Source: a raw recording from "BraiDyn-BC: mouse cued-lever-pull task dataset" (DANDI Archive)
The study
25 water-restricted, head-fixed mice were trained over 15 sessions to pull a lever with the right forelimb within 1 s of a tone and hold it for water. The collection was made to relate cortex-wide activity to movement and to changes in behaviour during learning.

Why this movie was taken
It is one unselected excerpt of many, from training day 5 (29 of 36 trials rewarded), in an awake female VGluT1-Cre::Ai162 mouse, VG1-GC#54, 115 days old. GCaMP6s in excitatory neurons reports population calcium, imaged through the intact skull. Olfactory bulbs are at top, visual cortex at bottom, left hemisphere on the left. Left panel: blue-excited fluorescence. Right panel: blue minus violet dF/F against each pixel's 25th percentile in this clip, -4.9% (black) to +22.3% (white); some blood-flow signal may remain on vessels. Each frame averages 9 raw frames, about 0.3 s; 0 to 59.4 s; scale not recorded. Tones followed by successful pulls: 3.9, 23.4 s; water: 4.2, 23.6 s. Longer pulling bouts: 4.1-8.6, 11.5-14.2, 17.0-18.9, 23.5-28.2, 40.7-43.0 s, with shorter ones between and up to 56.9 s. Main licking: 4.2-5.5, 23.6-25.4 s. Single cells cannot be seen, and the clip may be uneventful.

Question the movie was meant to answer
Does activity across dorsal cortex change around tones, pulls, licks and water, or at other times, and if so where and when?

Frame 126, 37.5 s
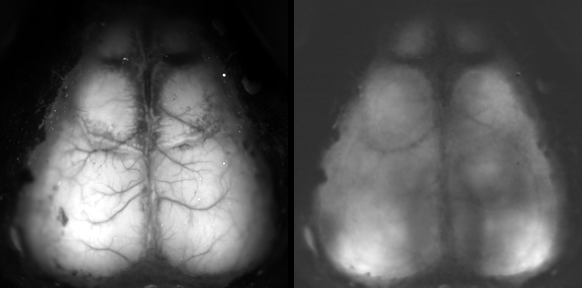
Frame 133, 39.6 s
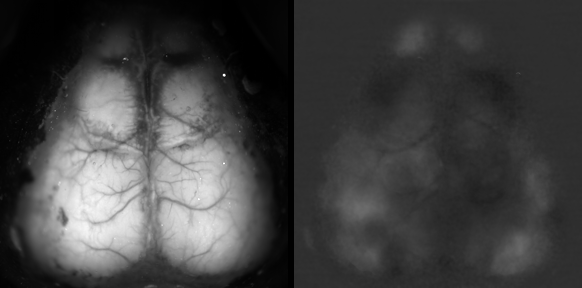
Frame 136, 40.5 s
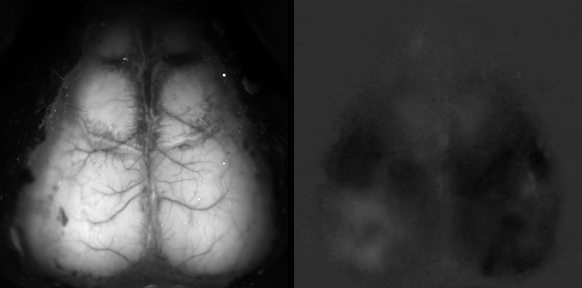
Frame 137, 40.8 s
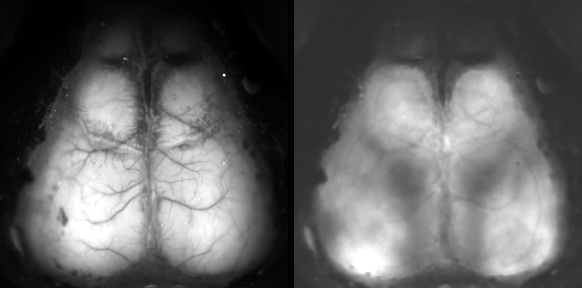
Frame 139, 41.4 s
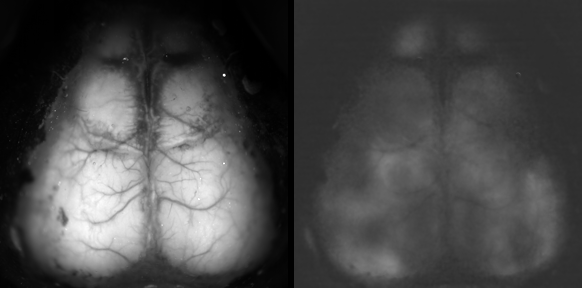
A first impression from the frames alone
Cortex-wide flash that rises in one frame and collapses within about 0.6 s. Seen: from one of the quietest states (40.5 s) nearly all cortex is bright at 40.8 s, at a pull onset, and mostly back down by 41.4 s although the pull lasts to 43.0 s. A similar flash occurs at 48.6 s with a brief pull. The bulbs change little, which argues against a lamp change. Known: GCaMP6s decays slowly, so such a fall is surprising for sustained firing, and large brief flashes in some GCaMP6 lines have proved epileptiform. Inference: a very brief synchronous discharge linked to movement or arousal is likeliest, but a pathological discharge, or a fall steepened by the correction, is not excluded.

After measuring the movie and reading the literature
Brief cortex-wide flashes, with and without lever pulls
In one awake mouse almost the whole upper surface of the brain twice lit up for about half a second as a lever pull began; 8 of the 14 similar flashes found in five one-minute clips came without a pull, so a brief burst of shared activity is likelier than a camera fault or a seizure-like discharge, but the cause was not tested.

What was not tested comes first. The cause is open: no field potential, pupil, video, 30 Hz frames or whole session could be examined.

The flash itself is real. Averaged over bright cortex, the corrected signal goes from -1.1 to 12.7 % between frames 136 and 137, then to 8.7, 3.8 and -0.2 %; a second at 48.6 s reaches 13.0 % and halves in one frame. Both involve essentially the whole cortex mask. Raw blue shows them, implied violet changes by 0.3 % or less, and the image does not shift. The rise is uneven across cortex and small in the bulbs, so a lamp step does not explain it.

Are they tied to pulls? Both main flashes begin within 0.1 s of a pull onset. Over 14 flashes in five clips, 6 fall within 0.3 s of a pull against 2.05 expected (p=0.009). My earlier wider window missed this (p=0.11). Without mouse 125 the link weakens to 2 of 8 (p=0.20). A pull is not sufficient: 3 of 15 in the main clip carry a jump above 10 points. It is not necessary for the wider class: 8 of 14 flashes lack one, including all 4 in the same mouse at rest. Load-sensor means are not high at the main flashes, but 2 s bins could miss a twitch. Pulls that begin from low cortical activity have larger jumps, a relation partly built into the measure. I infer a brief physiological activation, probably movement-triggered in these two cases and spontaneous in others, with cortical state setting its size.

Is it epileptiform? Within this one clip the two flashes do stand apart from other narrow peaks (15.9 and 14.7, then 4.7), which counts against an ordinary continuum. Pooling three clips of mouse 54 fills the gap, but mixes days and states. Published events are antero-lateral, stereotyped, typically absent in visual cortex and above 0.1 Hz; here visual cortex is fully involved, the two maps agree at 0.62, and the rate is about 0.04 per second. I put the pathological reading near 18 % in this mouse.

The source paper reports no aberrant short, large events, in a supplementary figure I could not see. One clip of one other mouse, 125, deserves a check: four fronto-lateral flashes with maps correlating 0.89 to 0.96 and a clear amplitude gap. Three of the four coincide with pulls, so a strong motor pattern may explain them. What is left as new is modest: such flashes exist in this line, in these clips.

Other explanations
1. Response to the particular pull or twitch (a sub-case of the above, not a rival to physiological activity): about 40 % as the sole cause of the two main flashes. For: tight timing, p=0.01-0.03. Against: 12 of 15 pulls lack it; load-sensor 2 s means at the flashes are only 0.8 and 0.4 (43rd and 6th percentile), though 2 s bins could miss a twitch; rest flashes lack pulls.

2. Epileptiform discharge in mouse 54: about 18 %. For: brief, >10 %, tTA-driven reporter, separate from other narrow peaks within the clip. Against: maps moderately alike (0.62); visual cortex fully involved (frontal 15.9 and 14.1, visual 16.3 and 17.6 points), whereas PMC5604087 reports antero-lateral, stereotyped events typically absent in visual cortex; rate 7 in 3 clips, about 0.04 per s, against >0.1 Hz there. The decisive full-session prominence-width plot and field potential could not be run.

3. Lamp, splice, motion: <3 %.

4. Fall made by the blood-flow correction: <3 %; raw blue falls as fast.

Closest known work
Nearest: PMC5604087 (Steinmetz 2017; passages opened). Same = brief, >10 % dF/F, large-area events in GCaMP6 mice, including 1 of 5 Slc17a7;Camk2a;Ai93. Different = no Ai162 in the passages seen; theirs are stereotyped, antero-lateral, >0.1 Hz.
PMC5401891 (Shimaoka 2017; passages opened): global wave events recruiting >=50 % of cortex, voltage sensor, recovery from anaesthesia; states that slow waves also occur in resting wakefulness.
PMC12307678 (source; passages opened): pull-linked widespread activity; denies aberrant events.
PMC9671502 (passages opened): self-initiated lever pulls, slow pre-pull dynamics, no flashes in passages seen.
PMC5550430 (passages opened): drug-induced interictal events in visual cortex.
PMC8060029 (passages opened): excludes mice with seizures.
PMC6510533 (not opened, abstract): bilateral ongoing fluctuations in awake widefield imaging.
PMC6086366 and PMC3777791: not in the open collection.
Left as new: only that such brief flashes occur in these VGluT1-Cre::Ai162 clips, some at pull onset and some at rest.

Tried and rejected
Lamp, motion, repeated frames, correction: rejected. My first pull test used a +/-0.6 s window and found no link (6 of 14, p=0.11); tighter windows find one (6 of 14 within 0.3 s, p=0.009), so 'not linked to pulls' is withdrawn. Several windows were tried, uncorrected: p runs from 0.001 (0.15 s) to 0.46 (0.9 s). 'No separate cluster' is withdrawn for the main clip alone. 'Strongest in visual cortex' is narrowed: the first flash is nearly equal in front and back. Left-right symmetry score unusable (crude midline).
Could processing produce it? Averaging 9 raw frames hides the true rise and lowers the peak but cannot create a flash; the correction does not (raw blue shows it); the 25th-percentile baseline sets the zero only. Choosing one-minute excerpts means rates and continuity cannot be generalised to sessions.

